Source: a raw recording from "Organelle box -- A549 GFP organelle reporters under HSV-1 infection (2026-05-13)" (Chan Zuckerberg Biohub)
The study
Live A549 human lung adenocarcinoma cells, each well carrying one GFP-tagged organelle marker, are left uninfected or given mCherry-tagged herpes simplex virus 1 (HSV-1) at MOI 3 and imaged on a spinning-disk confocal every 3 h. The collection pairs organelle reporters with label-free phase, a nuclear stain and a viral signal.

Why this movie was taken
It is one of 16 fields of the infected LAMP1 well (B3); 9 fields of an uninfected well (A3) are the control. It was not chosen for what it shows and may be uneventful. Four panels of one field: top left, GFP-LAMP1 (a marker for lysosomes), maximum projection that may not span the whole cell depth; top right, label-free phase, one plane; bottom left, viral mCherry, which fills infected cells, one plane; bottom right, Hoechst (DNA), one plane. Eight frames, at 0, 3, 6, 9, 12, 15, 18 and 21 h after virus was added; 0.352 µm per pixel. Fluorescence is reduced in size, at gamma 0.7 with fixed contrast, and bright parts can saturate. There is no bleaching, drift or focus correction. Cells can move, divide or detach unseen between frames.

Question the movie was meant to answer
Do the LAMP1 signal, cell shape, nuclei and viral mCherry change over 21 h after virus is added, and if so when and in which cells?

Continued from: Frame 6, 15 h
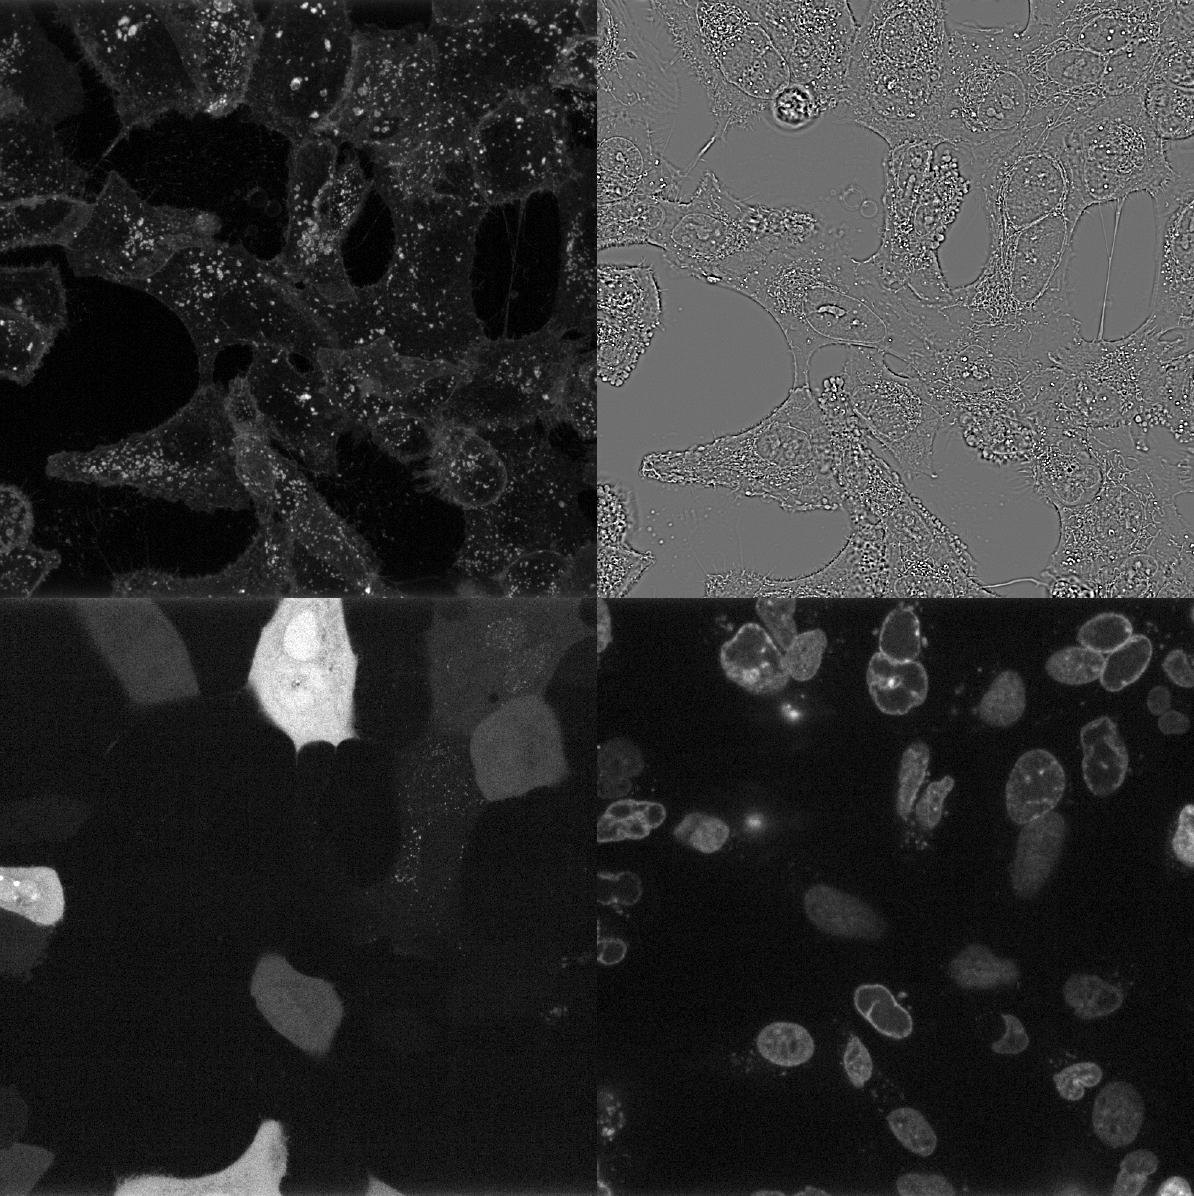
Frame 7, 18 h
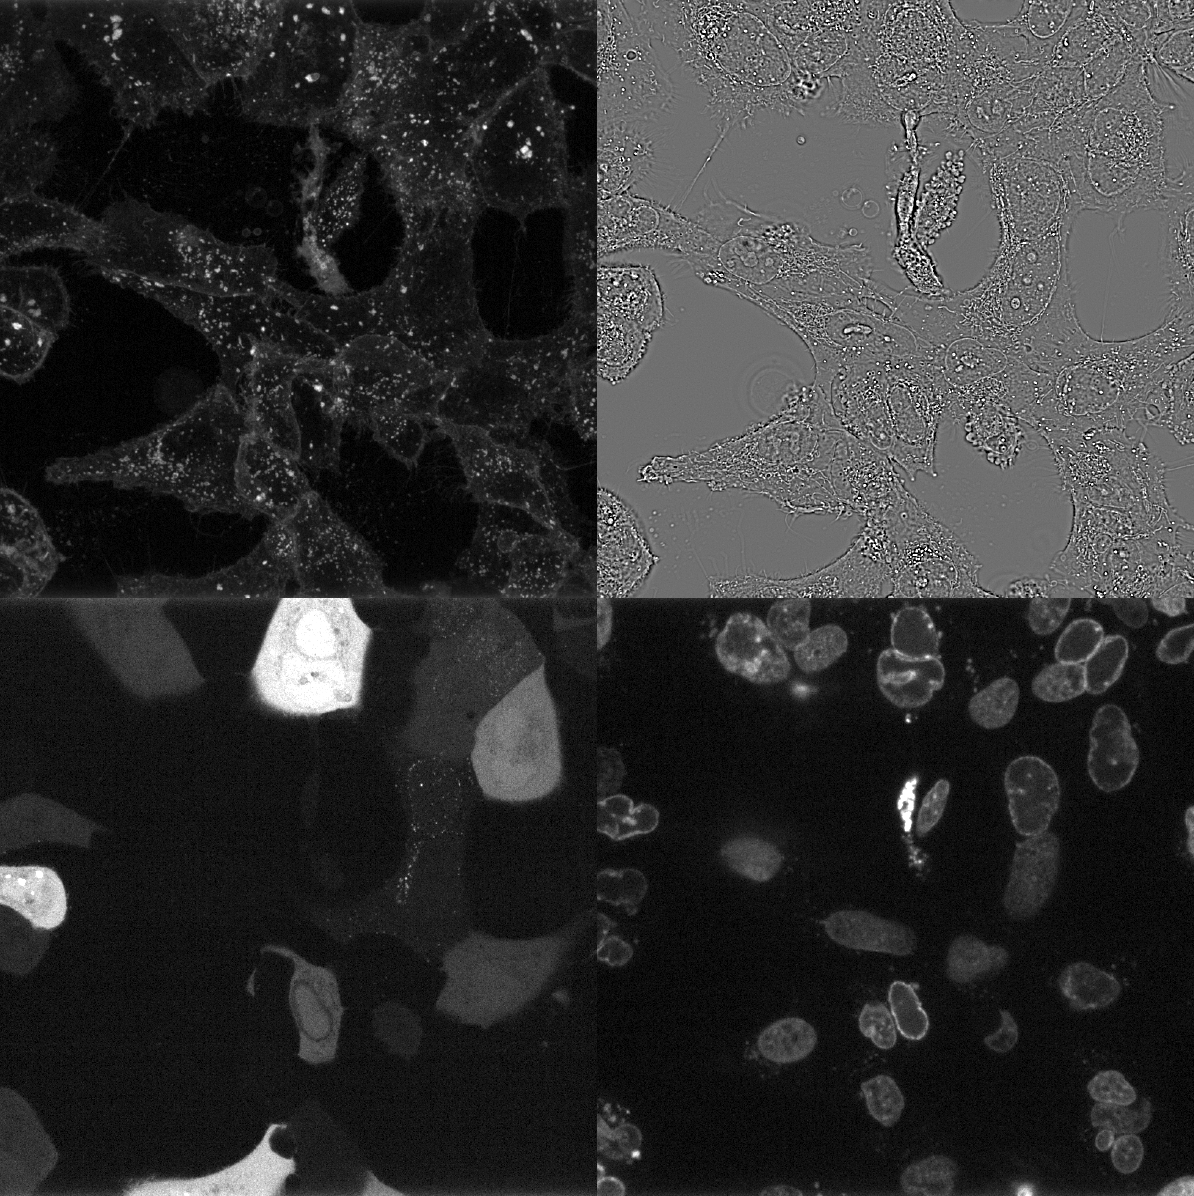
Productive infection is still spreading unevenly, but the most complete collapse is in a cell with only faint viral mCherry. Below the top positive cell, one of two adjacent granular cells has shrivelled to a strand with intensely Hoechst-bright, fragmented DNA and smeared LAMP1, so it is dying; the strand is just brighter than background in mCherry, whether from early infection or from being condensed. Its reporter-negative neighbour keeps an intact nucleus. Early infection, bystander death or stress could explain this.

A broad cell at the right has become clearly positive, its nucleus now more hollow and rimmed; the compact cell with a crescent nucleus is faintly positive. The strongly hollowed lower central cell has contracted, leaving a tail. Viral mCherry also appears to stand out in the second nucleus of the top cell, as expected if nuclear accumulation is general, though the signal is near saturation. The positive cell at the upper right brightens as large LAMP1 bodies gather near its nucleus, a second case of lysosome consolidation.

The 15 h death below the upper gap still looks probable. The condensed Hoechst spot is gone, but the cell now spread there appears to be the surviving neighbour, which carries one nucleus and a blebbed remnant on its surface; the other nucleus has not returned.

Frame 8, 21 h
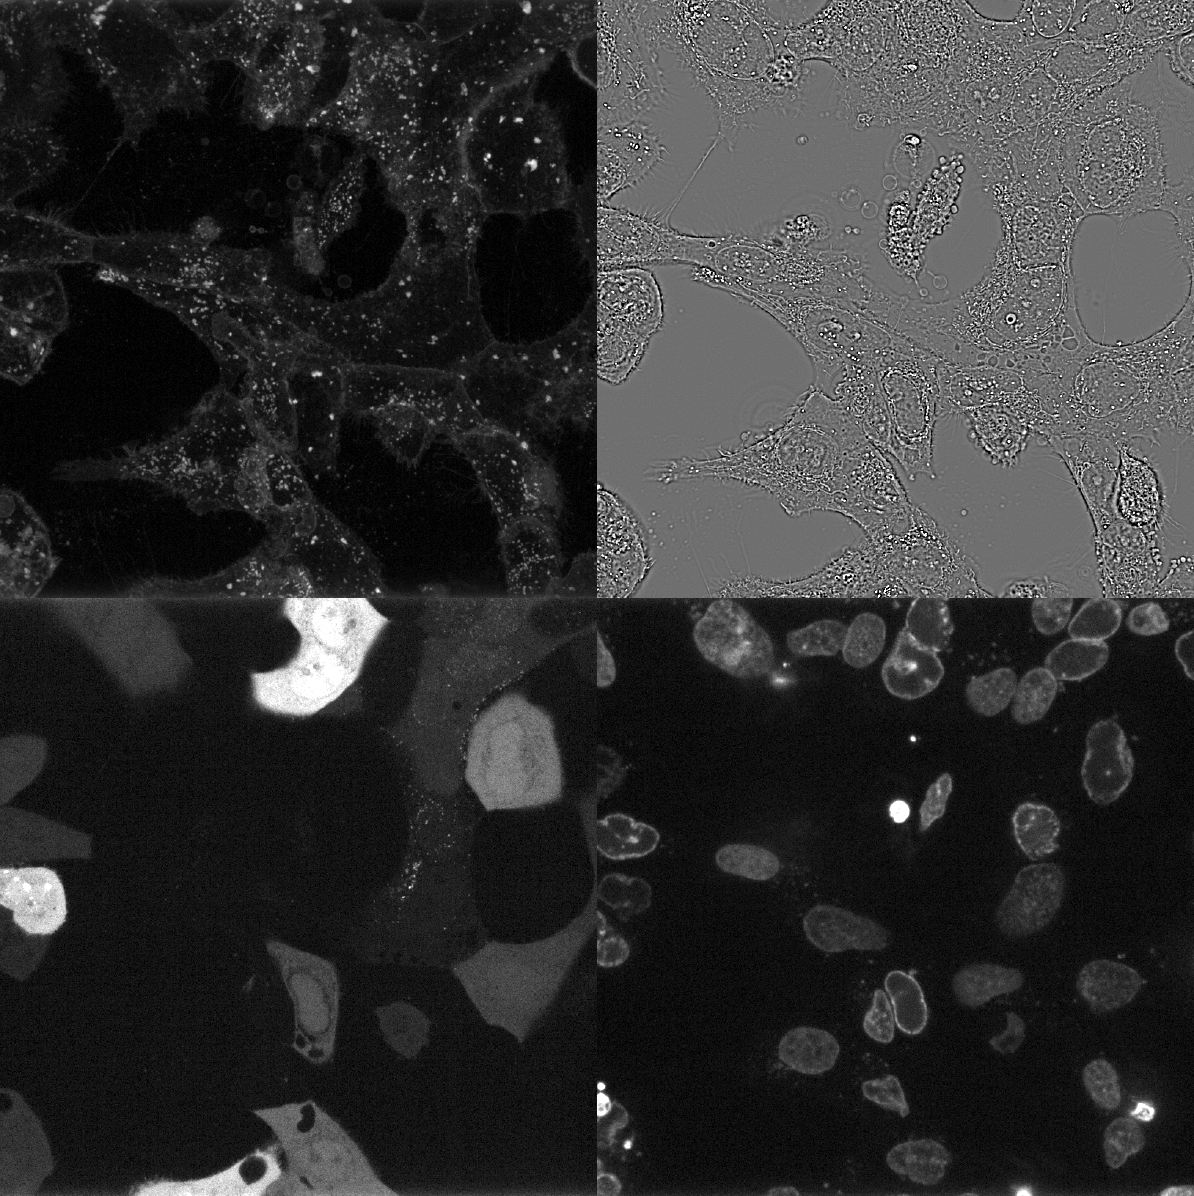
Cell death and viral expression are advancing side by side, mostly in different cells but no longer cleanly so. The dying granular cell's DNA fragments have condensed into one compact ball as its LAMP1 signal fades, while its reporter-negative neighbour still keeps an intact nucleus. A second cell, in the lower-right cluster, has rounded up with condensed, Hoechst-bright DNA and no detectable mCherry; it is probably dying, though rounding for mitosis cannot be excluded. At the lower-left border, intensely Hoechst-bright DNA globules lie within the outline of mCherry-positive cytoplasm, one of them in a reporter-excluding hole edged by LAMP1. Either an infected cell is dying there or a live one has engulfed a neighbour's remains.

Two more cells turn clearly mCherry-positive, one at the left edge and one beside the bright bottom-edge cell. The lower central cell draws in its tail and gains reporter-excluding holes, probably vacuoles. The punctate cell's diffuse signal stays low although one of its nuclei is smaller and more strongly rimmed; mCherry puncta also line the upper-right positive cell's border, perhaps virions or vesicles.

That cell's large LAMP1 bodies have dispersed again, so their gathering was transient but their enlargement persists; reporter-poor cells mostly keep fine puncta.

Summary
HSV-1 delivers its genome to the nucleus, where expression and replication reshape chromatin; viral mCherry reports that expression only after enough product accumulates. From 0 to 6 h the A549 sheet, with scattered LAMP1-positive lysosomes, closes its gaps: open area falls from about 15% to 9%. At 6 h some cells contract and several nuclei show granular nucleoli while no mCherry is detectable. Two cells are clearly positive at 9 h (a third faintly), about eight at 12 h and about sixteen by 21 h, with very different brightness. Many positive nuclei become hollow with a chromatin rim, as known for replication compartments (PMC6832731). LAMP1 bodies in strongly positive cells become fewer and larger, probably through lysosome fusion or swelling, while most reporter-poor cells keep fine puncta. Clefts with retraction fibres open at 9 h, and open area then rises to about 29% at 21 h. Condensed or fragmented DNA marks probable deaths from 12 h on, mostly in cells with little or no mCherry; at 21 h bright DNA globules also lie within mCherry-positive cytoplasm.

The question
Yes for timing, partly for cause. All four features change. Viral mCherry clearly appears between 6 and 9 h and spreads asynchronously (9, 12, 15 and 21 h). Nuclear hollowing tracks it well from 9 h, particularly in the top, lower central and left-edge cells, and granular nucleoli at 6 h came before mCherry in several cells. LAMP1 enlargement is seen from 12 h in single cells; pooled, about 27% of bodies in strongly positive cells are large at 21 h against 14% in mCherry-negative ones. Overall LAMP1 signal and puncta number also fall without virus, so that decline is not specific. Sheet opening is probably virus-linked: three uninfected fields kept closing (open area 26 to 6%, 42 to 7%, 31 to 14%), while a second infected field closed and then reopened (12, 3, 15%). But fields of one well are not independent, and reporter-negative cells retract too. Fragmented DNA also occurs in uninfected fields, so the deaths cannot be assigned to virus. Absence of mCherry does not prove absence of infection, and 3 h sampling loosens every onset time.

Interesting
1. The top cell's two nuclei progressed out of step: one was hollow at 9 h while the other's chromatin looked ordinary, and mCherry accumulated in one before the other. Each nucleus may host its own infection, or the cells may have fused. The lag is fairly clear, its cause is not. Live ICP4 or ICP8 reporters with a membrane marker would tell.

2. Granular nucleoli at 6 h marked cells that turned mCherry-positive at 9 to 15 h, while a nearby nucleus with compact nucleoli stayed negative. HSV-1 redistributes nucleolar proteins (PMC3019417), so phase might flag infection before the reporter does; this is a handful of nuclei, and focus matters. Test with a nucleolin or fibrillarin reporter, scored blind against later mCherry.

3. Most probable deaths fell in reporter-poor cells, while the brightest cells stayed attached. HSV-1 encodes several apoptosis inhibitors (PMC4859980), so expression might protect cells; abortive infection, bystander death, background death or chance could also explain so few cases, and the lower-left globules may be an exception. Test with a caspase reporter, ICP0 staining, and many fields.

4. One central cell held mCherry puncta from 12 to 21 h with little diffuse signal. These could be virions taken up from neighbours, newly assembled particles or reporter in vesicles; I am unsure which. Capsid staining, LAMP1 colocalization and blocking viral DNA replication would help separate them.

